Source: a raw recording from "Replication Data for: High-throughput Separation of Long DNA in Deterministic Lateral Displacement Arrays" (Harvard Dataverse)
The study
The authors push purified, dye-stained DNA by pressure through PDMS micropillar arrays (deterministic lateral displacement) and test how DNA length, concentration and flow speed affect its sideways position. There are no cells or enzymes; motion is passive transport.

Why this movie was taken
It is one of a set filmed at the array inlet or outlet at different pressures and in two colour channels, so that sideways distributions of two DNAs can be compared. The sample mixes phage T4 DNA (166 kbp, 8 µg/mL) with phage lambda DNA (48.5 kbp, 24 µg/mL) in about 1x TE with Pluronic, fed in along one side next to DNA-free buffer. This is the inlet at 1000 mbar (mean gap speed about 8600 µm/s, inferred). Grey is widefield Cy5 fluorescence from YOYO-3-stained lambda DNA; T4 was filmed separately. Pillars are unstained (pitch about 18 µm, gaps 2.8 µm, row shift 1/50). Flow is inferred to run bottom to top. 10x, 1.6 µm/pixel; 148 consecutive frames 101.7 ms apart, 0 to 14.96 s, exposure 100 ms. Moving DNA is motion-blurred and pattern motion may be aliased. Flow start time is unknown.

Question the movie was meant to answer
Where across the array does lambda DNA lie at the inlet at this pressure, and does the stream change over time?

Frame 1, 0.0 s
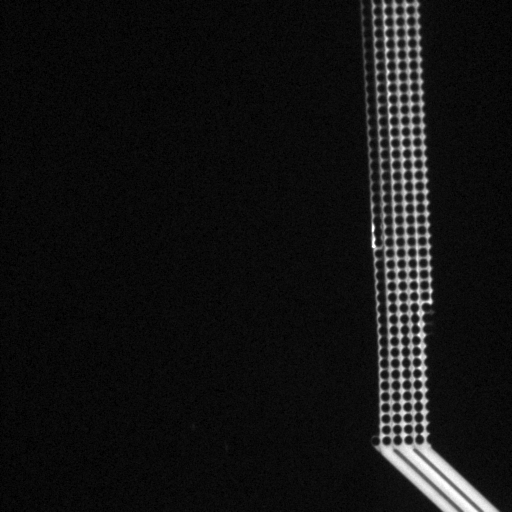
This is a passive sorter for long DNA. Pressure drives YOYO-3-stained lambda coils, mixed with T4 that this channel does not show, from a feed channel into a pillar array beside DNA-free buffer. Each row is offset by 1/50 of the pitch. Small particles follow the average flow in zigzags, while particles above a critical size, about 0.6 µm by the usual rigid-sphere estimate, are bumped along the tilted columns. Lambda coils at rest are wider than this, but they are soft, and shear at this speed should stretch them strongly, so their path is not obvious. The movie asks which lanes lambda occupies and whether that changes.

The array is already carrying DNA. Lambda fills a sharp-edged band about four to five pillar columns wide, outlining the unstained pillars as dark discs, while the neighbouring buffer region stays dark. The band leans toward the buffer with the columns, which any DNA confined between pillars would show, so the lean alone does not prove bumping. The buffer-side lane thins downstream from the entrance onward, as it would if some DNA followed the average flow out of it. A very bright patch on that edge is probably DNA caught on pillars; the still dimmer lane beyond it could also reflect local obstruction. The inferred gap speed, averaged over gaps and wider spaces, gives about 3 mm/s, so each molecule crosses some 17 of the 40 visible rows during one exposure and the lanes show time-averaged DNA density, not individual coils.

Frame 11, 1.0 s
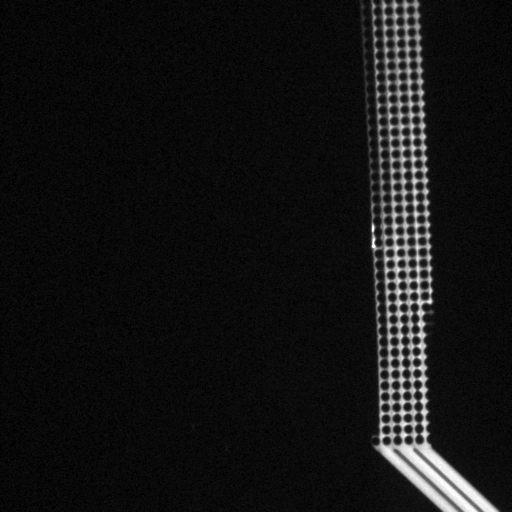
The lambda stream holds its lateral position, so over this second the inlet is close to steady state. At about 3 mm/s, the DNA in view is replaced roughly four times, yet the same lanes stay filled, both edges stay on the same columns and the buffer stays dark. The pattern is therefore set by the feed and the pillar geometry, with no detectable spreading into the buffer.

The bright patch on the buffer-side edge stays on the same pillars despite this fast flow, which strengthens the reading of caught DNA. The lane beyond it becomes dimmer from about 0.7 s, losing roughly a third of its DNA by 1.0 s, so the supply past the patch is not constant; a local obstruction or diversion is possible alongside DNA leaving that lane. Within the inner lanes, brighter and dimmer stretches come and go from frame to frame, and this flicker is far stronger in the downstream half than at the entrance. Much of the unevenness therefore probably arises inside the array, perhaps from stretched coils disturbing the flow, rather than being delivered by the feed.

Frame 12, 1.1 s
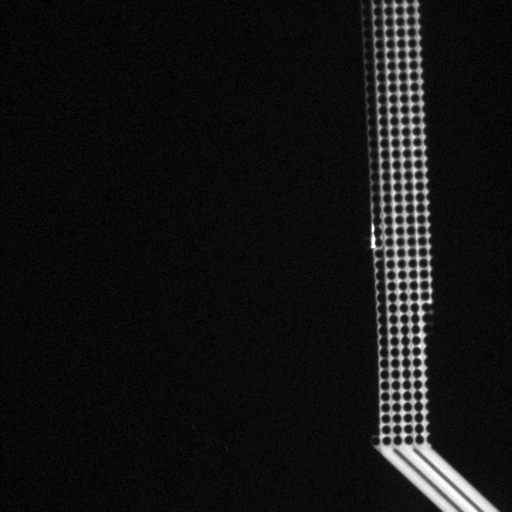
The DNA caught on the buffer-side edge appears to be gaining material while the rest of the lambda stream runs on unchanged. In one frame the patch goes from two separate bright stretches to a thicker, brighter, nearly continuous strip. It still spans the same two or so pillars, with its upstream end fixed. Passing molecules are probably snagging on strands already held there. A held clump shifting or being compressed by the flow could look similar, and one frame cannot show whether the gain lasts.

Beside the patch, the first lane inward now looks dimmer and uneven, as if the clump were locally diverting flow or DNA, although lane brightness also flickers between frames. The edge lane downstream stays faint, but it is already thin upstream of the patch, so the clump alone may not explain its low DNA content. Both band edges keep their columns and the buffer stays dark, so the lateral position of lambda has not changed.

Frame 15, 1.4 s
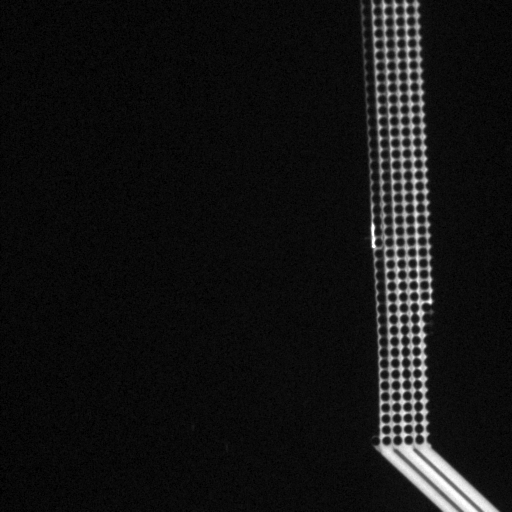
The caught DNA on the buffer-side edge keeps the material it gained at 1.1 s while the flow reshapes it. Its upstream part is thick at 1.1 to 1.3 s; by 1.3 s the downstream tip has also brightened and lengthened slightly, and at 1.4 s the clump is an even strip over the same two or so pillars, its upstream end still fixed. Its total signal stays about a third above the level of the first second, though the brightest part is saturated and understates any mass change. The simplest reading is that passing strands snagged upstream and were then drawn out along the bundle by drag; unfolding of DNA already held is an alternative. A faint wisp on its buffer side is probably a loose strand.

The edge lane beyond the clump is at its emptiest around 1.2 to 1.3 s and has largely recovered by 1.4 s. That timing would fit the clump withholding DNA while it gained material, although the lane began to dim before the gain. The first inward lane beside the clump remains thin and uneven, so the local disturbance of flow or DNA persists. Elsewhere both edges hold their columns and the wider buffer stays dark, so the stream is not shifted.

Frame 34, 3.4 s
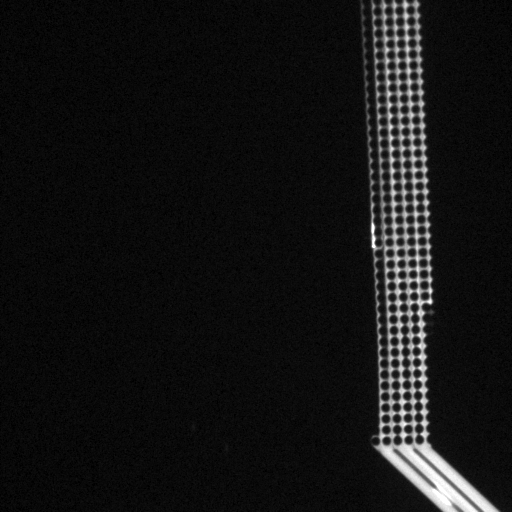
The feed keeps the lambda stream in steady state through these two seconds. Both edges stay on the same columns, the buffer-side lane remains sparse downstream and no DNA appears in the buffer.

The caught DNA still holds its upstream end on the same pillars, while its brighter segments rearrange back and forth without further net growth, as expected of a tethered bundle under drag. A faint arc joins that end to the next lane around a neighbouring pillar. This could be strands draped over the pillar or passing DNA diverted around a partly blocked gap, and either would help explain the thin lane alongside.

The new feature is upstream. At 3.3 s a compact, very bright mass, probably a DNA aggregate, enters view in the feed, which two dark lines divide into three streams. It straddles the line between the buffer-side and middle streams, most of it in the buffer-side one, with a thin strand reaching into the middle one. By 3.4 s it has advanced about 30 µm. The feed should run at roughly 2 mm/s if it carries the flow that enters these lanes, so the mass is creeping several times too slowly for free transport. It is probably draped across the divider and being dragged along it rather than firmly stuck.

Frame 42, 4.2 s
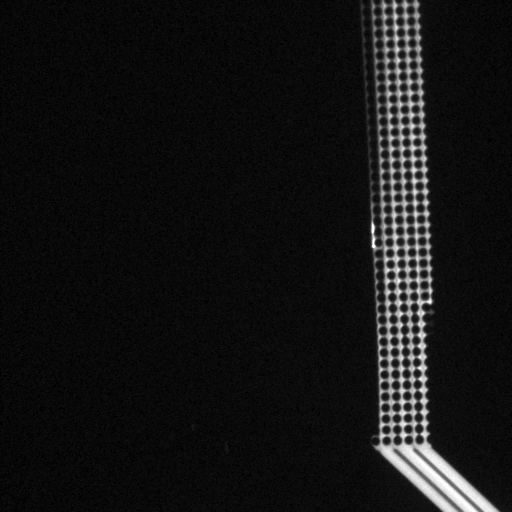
The aggregate seen in the feed has passed through the array as a pulse without clogging it. At 3.5 s it is still draped across the divider but now mostly in the middle stream; by 3.6 s it has let go and been drawn into the third lane from the buffer edge. The bright streak then runs down that one lane at about 17 rows per frame, or 3 mm/s, and has left by about 4.0 s, when the feed looks normal. This supports brief holding on the divider, and the stream it slipped into probably decided its lane. The streak confirms the flow direction, and its speed matches the inferred gap speed averaged over gaps and wider spaces. Staying in one lane for 40 rows does not show bumping, because DNA following the flow would also shift by less than one column.

At 4.2 s a second, different event begins. The edge lane beyond the clump loses almost half its DNA, while a denser stretch lies in the edge and second lanes just upstream of the clump. No packet is seen entering, so it may have formed among the pillars. The clump stays anchored but is slimmer, both band edges hold and the buffer stays dark.

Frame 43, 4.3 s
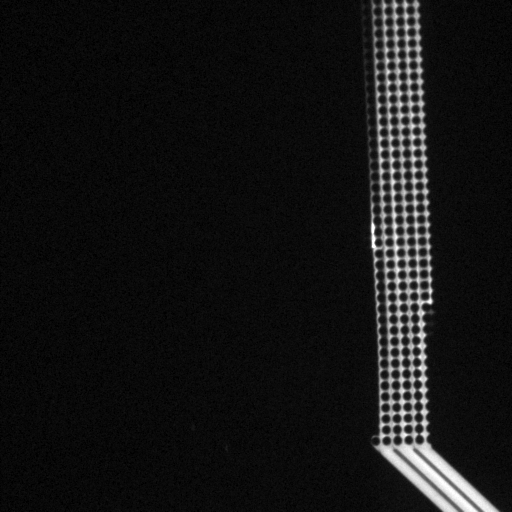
A dense stretch of lambda now runs down the second lane while the edge lane beside it stays depleted. The second lane is up to half again as bright as usual from beside the anchored clump to about twelve rows beyond it, and the bright stretch has moved roughly ten rows downstream since 4.2 s. In the edge lane, the DNA upstream of the clump is denser than usual, yet beyond the clump the lane holds only about half its usual amount. DNA arriving along the edge may therefore be held back or turned into the second lane at the clump. The second lane was already dense upstream of it, so a patch arriving across both lanes, behind a DNA-poor gap, would also fit.

The clump fills in from two segments to a nearly continuous strip over the same pillars as the dense DNA goes by. The other inner lanes remain filled and the buffer dark, so none of this appears as sideways spread.

The edge away from the buffer does not keep one column along its whole length: it steps outward about one lane some 13 rows in. That step is unchanged here, so it probably reflects the device boundary, perhaps with some caught DNA.

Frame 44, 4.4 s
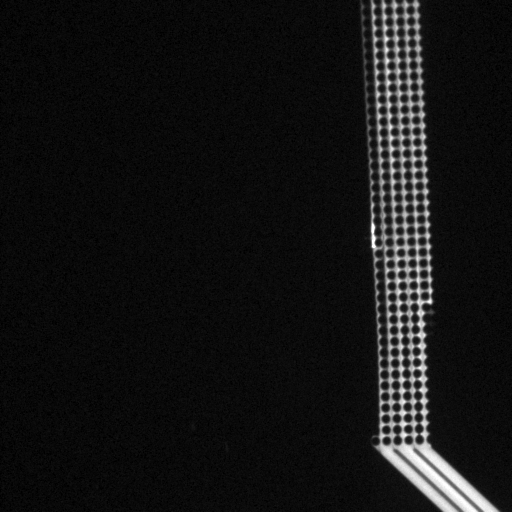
The dense stretch in the second lane is leaving and the buffer-side lane has regained its DNA. The stretch is still about half again as bright as usual but now lies 25 to 40 rows from the entrance. It has moved about ten rows per frame, or nearly 2 mm/s, slower than the 3 mm/s of the earlier packet. The edge lane is back at or above its usual density from the anchored clump to the end of the view, though still fainter than the inner lanes. Its depletion was a brief gap in delivery, not a lasting loss.

Beside the clump, the second lane has dropped back to its thin, uneven state, so its fullness at 4.3 s was this passing pulse. The sequence of an edge-lane gap, a second-lane pulse and an edge-lane refill fits the clump briefly turning edge-lane DNA aside, but a dense patch with a DNA-poor gap ahead of it would look much the same.

The clump keeps its anchor and length, with only minor reshaping. The other inner lanes stay filled and the buffer stays dark, so the stream has not moved sideways.

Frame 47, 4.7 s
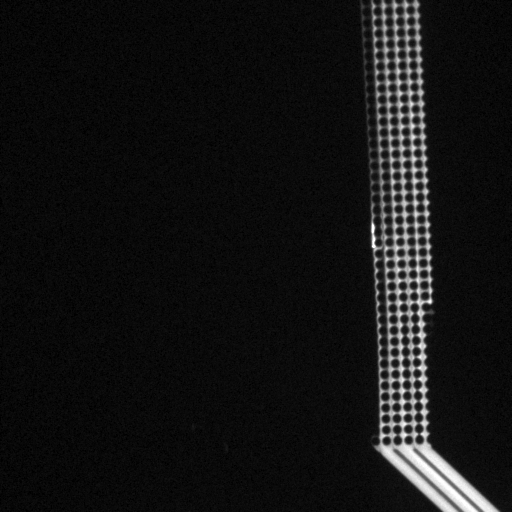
The second-lane pulse clears by about 4.5 s with nothing left behind, and the lambda stream stays in its lanes, but delivery along the buffer-side lane thins again. The edge lane keeps its usual density through 4.5 and 4.6 s, then at 4.7 s loses about 40% over the stretch well beyond the anchored clump, while remaining clearer just downstream of it. The lane is therefore supplied unevenly rather than steadily depleted.

This time the second lane shows no matching rise: beside the clump it stays thin and wavy, and further downstream it settles toward its usual level. One fading therefore does not show DNA being passed from one lane to the other, although any response could come later than this frame. Intermittent shedding or holding by the clump, or uneven flow in an already sparse lane, remain possible.

The clump keeps its anchor and length, with only slight thinning between its brighter segments. The feed, other inner lanes, outer step and dark buffer are unchanged, so this fluctuation does not shift the stream sideways.

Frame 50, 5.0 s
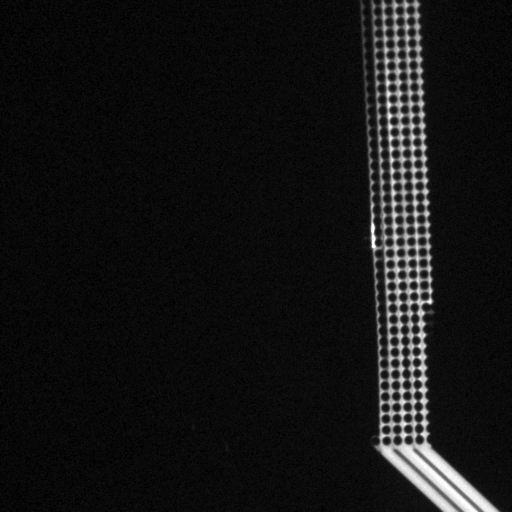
A smaller dense stretch of lambda forms in the third lane, the lane that carried the aggregate. It is first distinct at 4.9 s, about 20 rows in and just beyond the level of the anchored clump, and by 5.0 s it reaches beyond row 30, which fits transport with the flow. Neither the feed nor the first rows of this lane brighten beforehand, although a packet entering from the feed would have shown there for an exposure. The concentration therefore probably builds up within the array rather than arriving from the feed. Stretched DNA makes the fluid elastic, and uneven flow around pillars could bunch it; the clump nearby may add to this.

The buffer-side lane recovers beyond the clump by 5.0 s, supporting intermittent delivery. The second lane turns diffuse and dim at 4.9 s, then sharpens into a thin line, so its density or DNA paths also fluctuate. The clump fills in slightly but keeps its anchor. A very faint spot beside it on the buffer side lies where a wisp showed at 1.1 to 1.4 s, so it is probably a loose strand of the clump. The band edges hold, and the wider buffer stays dark.

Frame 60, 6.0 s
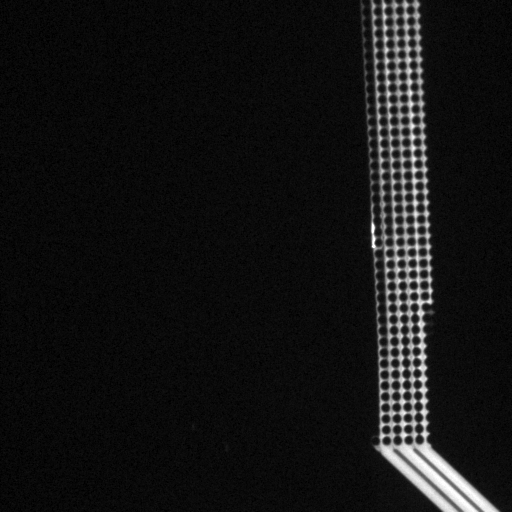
The lambda stream keeps its lanes while further dense stretches form and leave within it. The third-lane pulse reaches the end of the view by about 5.2 s with nothing left behind, as expected of loose DNA carried through rather than captured.

At 5.9 to 6.0 s a clearer one travels in the second lane. That lane brightens by over a third just beyond the anchored clump, and the bright stretch then spreads further downstream, while the entrance rows stay normal. At 6.0 s a weaker brightening, under a fifth, lies far downstream in the lane next to outermost on the side away from the buffer. The third lane is therefore not a uniquely favoured route, and these stretches seem to arise among the pillars rather than at one entry point. The edge lane also has a brief surge at 5.0 to 5.1 s.

The clump keeps its anchor and length while its bright segments become slimmer, without further growth. The faint arc around the neighbouring pillar recurs, favouring a persistent draped strand or diverted path. The spot on the buffer side is gone, so that strand lies visible only at times. The edge lane is again sparse, both band edges hold and the buffer remains dark, so lambda's lateral position is unchanged.

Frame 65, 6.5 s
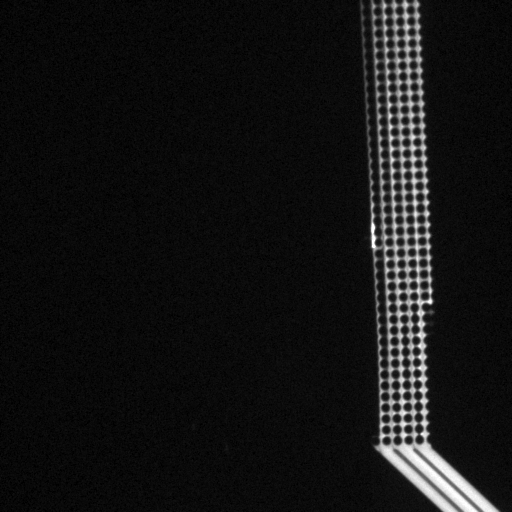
The lambda stream stays in steady state, and its sparse buffer-side lane again carries an uneven supply. Beyond the anchored clump this lane is faint at 6.4 s, then returns at 6.5 s as a thin, wavy line, so the array is not losing this DNA permanently. The spaces between that line and the next lane stay mostly dark, whereas those among the inner lanes are filled. Little DNA therefore seems to spread sideways between the two at any one row, as laminar flow allows whether coils are bumped or slowly shift across with the flow.

The brightening seen at 6.0 s in the lane next to outermost moves a few rows on and leaves the view at about 6.1 s. Another appears in that lane at 6.3 to 6.5 s and also shifts downstream, at roughly 0.5 mm/s or a little more. These are weak, but they behave as travelling dense stretches rather than fixed flicker, and they lag well behind the 3 mm/s expected of free DNA.

The clump fills in between its segments without lengthening or leaving its anchor. The faint arc around the neighbouring pillar remains, further supporting a draped strand or lasting diversion. Both band edges hold and the buffer stays dark.

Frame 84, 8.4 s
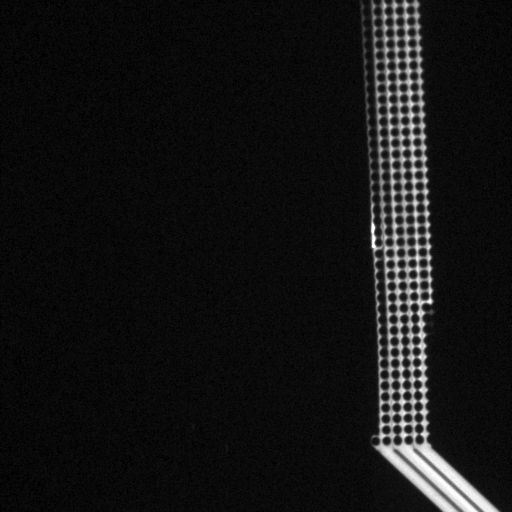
The feed holds lambda in the same lanes through these two seconds, while dense stretches keep travelling down single lanes. One passes along the second lane beyond the anchored clump at 6.7 to 6.8 s, with a weaker one at 7.0 s. In the third lane, a stretch is distinct about 25 rows in at 7.7 s, fills rows 28 to 40 at 7.8 s, is leaving at 7.9 s and is gone by 8.1 s; a briefer one follows at 8.2 s. They move with the flow, but the entrance rows stay normal, so they probably form inside the array.

At the entrance, the corner pillar on the buffer side becomes more clearly ringed by signal at about 7.6 s, fades, and is ringed again from 8.2 to 8.4 s. A little DNA is probably reaching round its buffer side as the sample-buffer boundary wavers, or from strands touching the pillar. The band edge downstream does not widen, so any shift is very local.

The clump's bright segments rearrange without lengthening, and the arc at its upstream end persists, as expected of anchored strands or lasting diversion. The edge lane remains sparse and the wider buffer dark.

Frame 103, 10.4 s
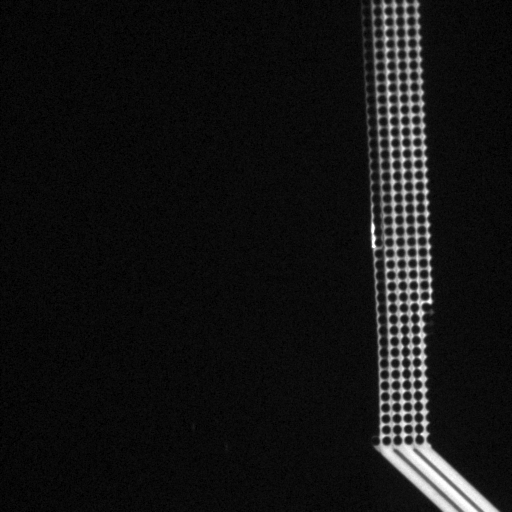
Dense lambda travels down both sides of the stream at about the same time. Along the lane next to outermost, away from the buffer, a bright stretch appears some 18 rows in at 9.3 s and moves to the end of the view by 9.7 s. It covers only about four or five rows per frame, or 0.8 mm/s, well below the 3 mm/s expected of free DNA. It may therefore be a slow concentration wave that DNA passes through, or DNA delayed near pillars. In the sparse buffer-side lane, a surge passes from beyond the anchored clump to the end of the view at 9.2 to 9.5 s, raising this lane by up to half, followed by a lean spell from 10.1 to 10.3 s.

At the entrance, the corner pillar on the buffer side keeps its clear ring until about 8.7 s, is weakly outlined until 9.5 s, then loses it from 9.7 to 10.3 s as the sample edge withdraws below the pillar, and is faintly outlined again at 10.4 s. This smooth advance and retreat favours a small shift of the sample-buffer boundary over caught strands. The established band edge further downstream keeps its column.

The clump keeps its anchor, length and arc, and the wider buffer remains dark.

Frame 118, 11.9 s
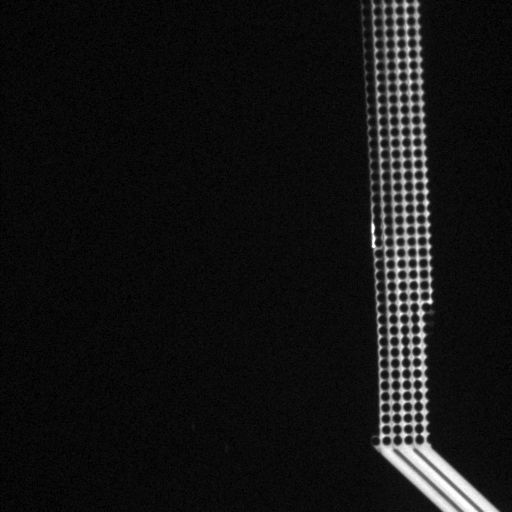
The lambda stream keeps its lateral position over this interval: both band edges hold their columns and the wider buffer stays dark. Within it, density still fluctuates downstream. The edge lane beyond the clump runs above its usual level at 10.6 s and again around 11.0 to 11.2 s, and at 11.2 s the second lane there is about a fifth to a third dimmer. The third lane dims briefly near the end of the view at 11.5 and 11.9 s. The entrance rows stay steady, so these changes arise within the array.

The caught DNA ends as slimmer, more separate segments, but keeps its anchor, length and arc. Since its gain at 1.1 to 1.3 s it has fluctuated around one level for more than ten seconds despite a constant supply of passing DNA. New strands therefore probably snag rarely, or are shed about as fast as they attach. Pluronic, which generally limits sticking to PDMS, may help. The first inward lane beside the clump remains thin, so the local disturbance persists.

Steady lanes are weak evidence of bumping. About 40 rows are visible, and at a 1/50 row shift bumped and flow-following DNA would separate by only 0.8 column. The best clue here is the edge lane's thinning along those rows, which leans toward flow-following for part of lambda but is confused by the clump.

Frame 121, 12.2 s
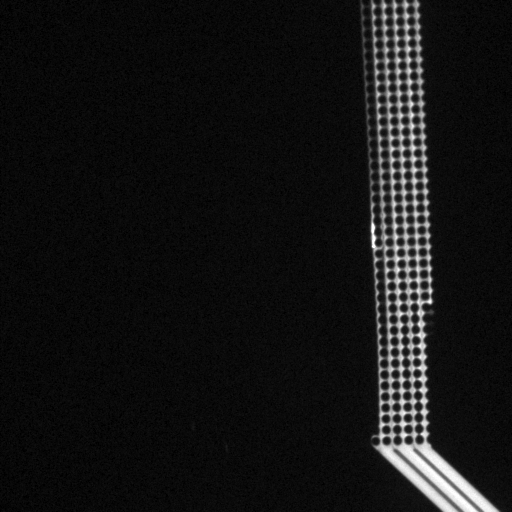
The feed keeps the lambda stream in the same lanes, while denser DNA passes along the two lanes nearest the buffer. In the edge lane, a dense stretch lies just upstream of the anchored clump at 11.9 to 12.0 s while the lane beyond it is faint; by 12.1 to 12.2 s that far lane has recovered to a clearer, thin, wavy line, still much weaker than the inner lanes. So DNA arriving along the edge seems to get past the clump after a short delay. At the same time the second lane carries a stretch about a quarter denser than usual, lying 22 to 29 rows in at 12.0 s and near the end of the view by 12.2 s.

The two lanes rise together here, so this episode does not show DNA being traded between them. Brief holding at the clump and uneven flow within the array both remain possible.

The clump's segments shift only slightly in thickness around the same anchor and length, consistent with held strands under drag. The second lane immediately beside it stays thin and uneven, so the local disturbance persists. Both band edges hold and the wider buffer stays dark.

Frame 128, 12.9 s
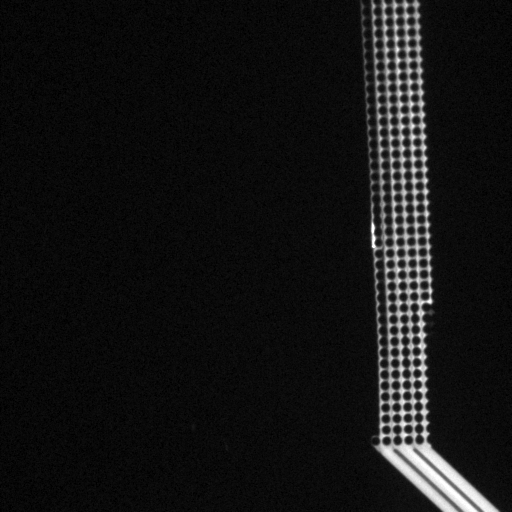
The lambda stream stays in steady state, with no change in its lateral position and no strong dense pulse. Both band edges hold their columns, the inner lanes stay filled and the wider buffer stays dark.

The sparse buffer-side lane again varies on its own: beyond the anchored clump it is near its usual level at 12.3 s, fuller at 12.4 to 12.6 s, weaker at 12.8 s and fuller again at 12.9 s. These swings are within this lane's usual range. Chance numbers of molecules are unlikely to cause them, because at 24 µg/mL even this sparse stretch should hold hundreds of coils and vary by only a few per cent. Bunching of DNA, at the clump or by uneven flow among the pillars, is more likely, and the same lane is far steadier near the entrance.

The clump keeps its anchor, length and arc, with only slight shifts in thickness, and the first inward lane beside it stays thin. The held DNA therefore still disturbs its immediate surroundings without redirecting the stream.

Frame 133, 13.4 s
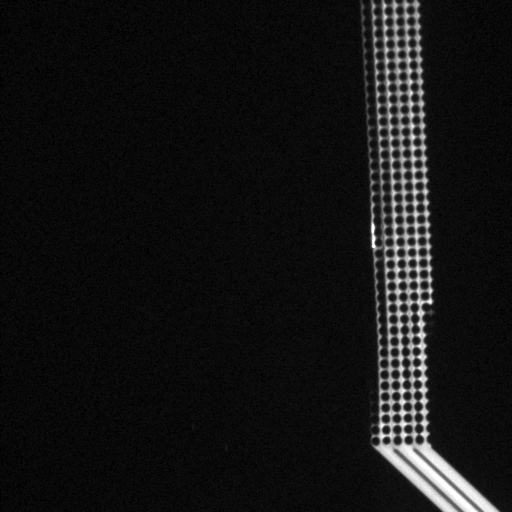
The lambda stream has begun to spill slightly past its buffer-side edge at the array entrance. The corner pillar is only faintly outlined until about 13.1 s. Signal then builds around it from 13.2 s, the second pillar is outlined at 13.3 s, and by 13.4 s both are clearly ringed, with a faint trail of DNA along the next column outward for about four or five rows. The first rows of the edge lane brighten as well. Some sample is probably now passing the pillar's buffer side because the sample-buffer boundary has shifted outward, perhaps through a small flow imbalance. A strand caught at the corner and shedding DNA could look similar, but would not so easily brighten the neighbouring lane. Unlike the earlier ringing of this pillar, DNA now reaches beyond it, but whether the trail lasts or extends is not yet clear.

Separately, the third lane carries a dense stretch that lies about 25 rows in at 13.1 s, reaches 30 to 37 rows at 13.2 s and is gone by 13.3 s, moving with the flow. The clump keeps its anchor, and the established lanes hold.

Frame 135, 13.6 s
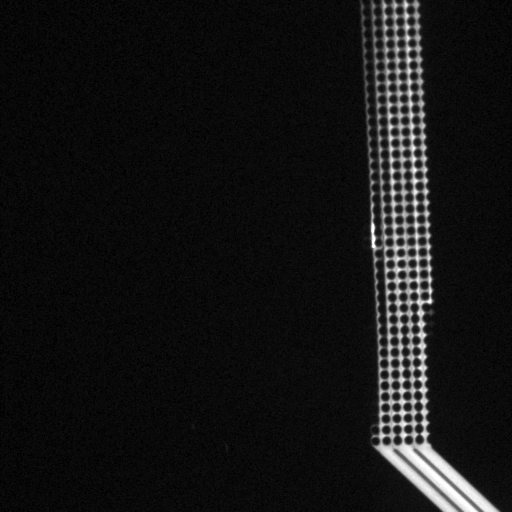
The spill into the buffer-side column was a brief pulse, not the start of a lasting widening of the lambda stream. At 13.5 s its faint trail reaches about ten rows into the array, roughly twice as far as at 13.4 s, so some DNA was carried downstream. By 13.6 s the trail has gone and only the few pillars nearest the entrance corner are still outlined. The sample-buffer boundary probably shifted outward for a few tenths of a second and then returned, although a strand shed from the corner remains possible.

Farther in, the edge lane beyond the anchored clump rises by about a third at 13.6 s, while the second lane there falls to about a fifth below its usual level at 13.5 s. The extra edge-lane DNA could come from the same outward shift at the entrance, or from DNA moving between the two lanes at the clump.

A very faint spot lies on the buffer side of the clump. The tail of the spill could have reached it, but a similar spot appeared there earlier without any spill, so a loose strand of the clump is more likely. The clump's anchor and both established band edges hold.

